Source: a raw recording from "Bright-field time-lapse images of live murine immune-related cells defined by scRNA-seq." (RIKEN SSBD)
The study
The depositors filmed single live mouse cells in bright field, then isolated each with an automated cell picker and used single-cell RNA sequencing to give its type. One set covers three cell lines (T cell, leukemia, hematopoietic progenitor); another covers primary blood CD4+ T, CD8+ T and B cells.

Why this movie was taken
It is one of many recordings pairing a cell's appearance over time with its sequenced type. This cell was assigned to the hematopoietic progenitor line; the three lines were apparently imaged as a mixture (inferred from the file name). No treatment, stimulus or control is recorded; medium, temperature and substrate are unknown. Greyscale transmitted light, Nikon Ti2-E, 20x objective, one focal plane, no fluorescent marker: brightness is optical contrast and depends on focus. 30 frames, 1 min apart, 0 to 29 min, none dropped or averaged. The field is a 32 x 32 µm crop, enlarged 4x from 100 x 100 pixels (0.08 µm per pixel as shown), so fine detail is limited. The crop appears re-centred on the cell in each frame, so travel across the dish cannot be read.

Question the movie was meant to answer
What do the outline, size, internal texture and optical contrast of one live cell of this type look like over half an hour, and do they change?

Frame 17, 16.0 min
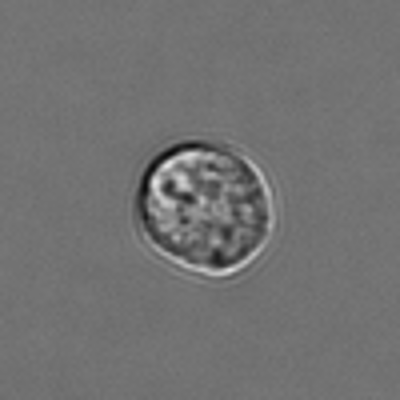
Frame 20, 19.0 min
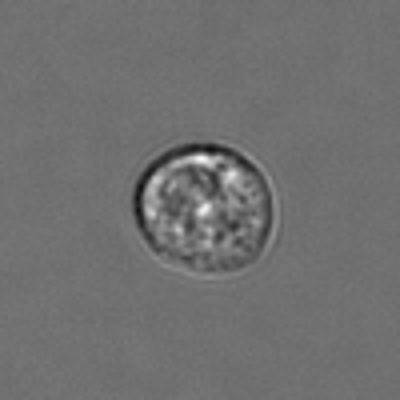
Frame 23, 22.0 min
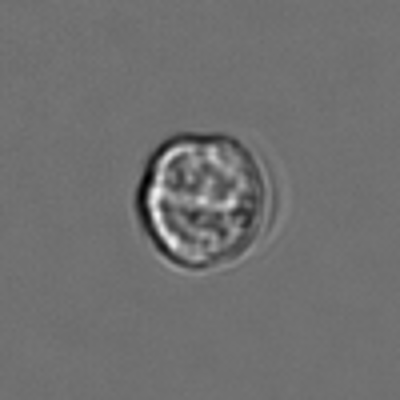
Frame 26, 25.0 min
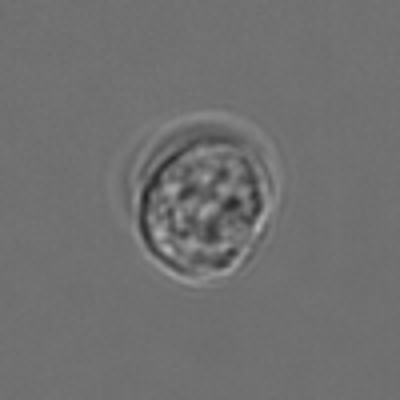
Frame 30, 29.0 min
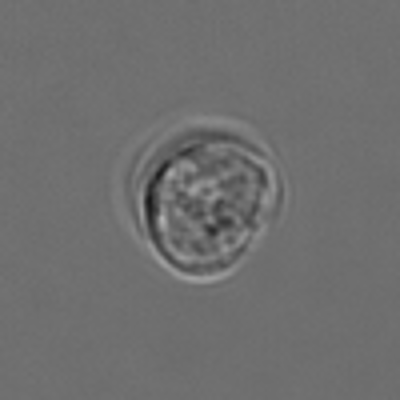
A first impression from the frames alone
The late faint outlines may all be arcs of one thin disc, about the size of the cell, lying at changing offsets from the body. Seen in frames: judged by eye, the faint arcs at 20, 21, 24 and 25-29 min have similar curvature, as if each were part of a circle of about 5 to 5.5 µm radius, close to the body's own radius. What changes most is the offset from the body: large toward the lower flank at 20 and 24 min, small toward the top at 21 and 25-29 min. Inference: the notes treat these as separate or fluctuating protrusions, but a roughly constant radius would suggest one object. It could be a flat skirt of the cell partly hidden beneath the body, which rolls or shifts over it. It could also be a cell ghost or detached vesicle stuck to the cell, or a displaced, defocused second image of the cell. The dome at 24 min lacks the body's mottling, which fits a thin or empty structure and argues against a simple sharp copy. If it is one persistent skirt, the cell did not make and withdraw a 5 to 6 µm protrusion within a minute.

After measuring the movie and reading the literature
Ghost outlines are blended exposures, not a cell skirt
The faint round outlines beside this cell late in the movie are most likely weak second pictures of the same moving cell, mixed in when two or more exposures were averaged, and not a membrane skirt, bubble or protrusion.

The reader saw faint arcs beside a hematopoietic progenitor cell and suggested one thin, cell-sized disc. The arcs are real in the file, in 9 of the last 10 frames. Fitted radii are 4.6 to 5.8 µm, close to the body, with offsets of 0.9 to 5.5 µm. The geometric hunch is roughly right, but the object is most likely the cell itself, recorded again.

What could not be tested comes first: the raw exposures are not available, so how they came to be combined is inferred. A search for a shifted copy of the cell's texture was uninformative, failing even where doubling is plain.

The decisive evidence lies where there is no cell. Background noise is steady in frames 1-20 and low in frames 21-30: 9 of 9 arc frames and frame 24, against 0 of 20 earlier frames. The drop is equal at all spatial frequencies, which averaging of independent exposures gives and blur does not. A skirt, bleb or ghost cannot quieten background micrometres away. Interior contrast falls too, and averaging two real frames with a shift makes a similar dome at similar noise. Frame 24 has low noise without an obvious arc, as expected if the cell hardly moved between exposures (inference).

Among five other movies, three have the noise drop. One of these, p4_83, has clear double outlines, one probably, and p9_94 none that is clear. The leukemia and T-cell movies have neither. The fit is imperfect: two faintly doubled frames of p4_83 (9 and 11) miss the noise cut, and its drop is weaker at high than at low frequencies.

Stitching of overlapping tiles is the likeliest cause, at about 75%. Noise differs across the crop in 9 of 10 low-noise frames here, against 3 of 20 others, with 16 of 26 against 4 of 64 in the other three movies together. The last frames need more than two exposures, as at a tile corner. Averaging over time or focal planes remains possible. Linear blending of tiles is standard in time-lapse mosaics. The record mentions no stitching, and the probable source paper could not be read.

So averaging during assembly of the raw data could produce the finding, and very probably did. The arcs are not evidence for a persistent skirt, nor for a 5-6 µm protrusion made and withdrawn in a minute. Outline measurements in such frames are unsafe: segmented area reached 168 µm² in frame 25, against 115-121 in frames 8-20. The result is a caution for six movies examined, not a rate for the dataset.

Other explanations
Persistent flat skirt under the body: explains the similar radius, but not quieter empty background in 9 of 9 arc frames and 0 of 20 earlier ones. About 2%.
Attached vesicle, ghost or second cell: same objection. About 1%.
Large transient or circling bleb: frame 25 taken alone looks like one, but a bleb does not change background noise. About 1%. A real bleb could coexist with averaging.
Optical second image within one exposure (reflection, defocus): would not lower noise. Under 1%.
Averaging from another cause (time resampling, averaging focal planes while the cell moves, variable frame averaging): gives ghosts and quieter background, but if applied to the whole frame it does not predict the noise difference across one crop. About 20%. The biological verdict is the same.

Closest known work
Nearest opened: PMC5504007 (MIST; passages read). It applies linear or non-linear blending where tiles overlap in time-lapse mosaics, and cites 'Mosaics of scenes with moving objects'. Same: a step that would create such ghosts. Differs: the passages read do not describe a ghosted cell or background noise as a test. What is left here is only a quality-control note for this dataset.
PMC11081631 (passages opened): uses the ALPS imaging and picking system with 21-plane z-stacks. The passages read do not mention stitching or averaging of exposures.
PMC4732040 (not opened; abstract): ghosting from moving foregrounds in stitched surveillance video.
PMC9337749 (not opened): bleb review, the biological alternative.

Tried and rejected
Texture autocorrelation for a shifted copy: no peak at the known offset even in p4_83, so not used as evidence either way.
Total image energy: too dependent on focus.
Gain-4 view: saturated.
Leukemia veil in frame 1 as another ghost: its background noise is normal (0 of 30 low frames), so it is probably a real protrusion.
The p15_93 bottom-strip readings of 2.19 and 2.40 in frames 21-22 are from a neighbouring cell entering the crop, not noise.

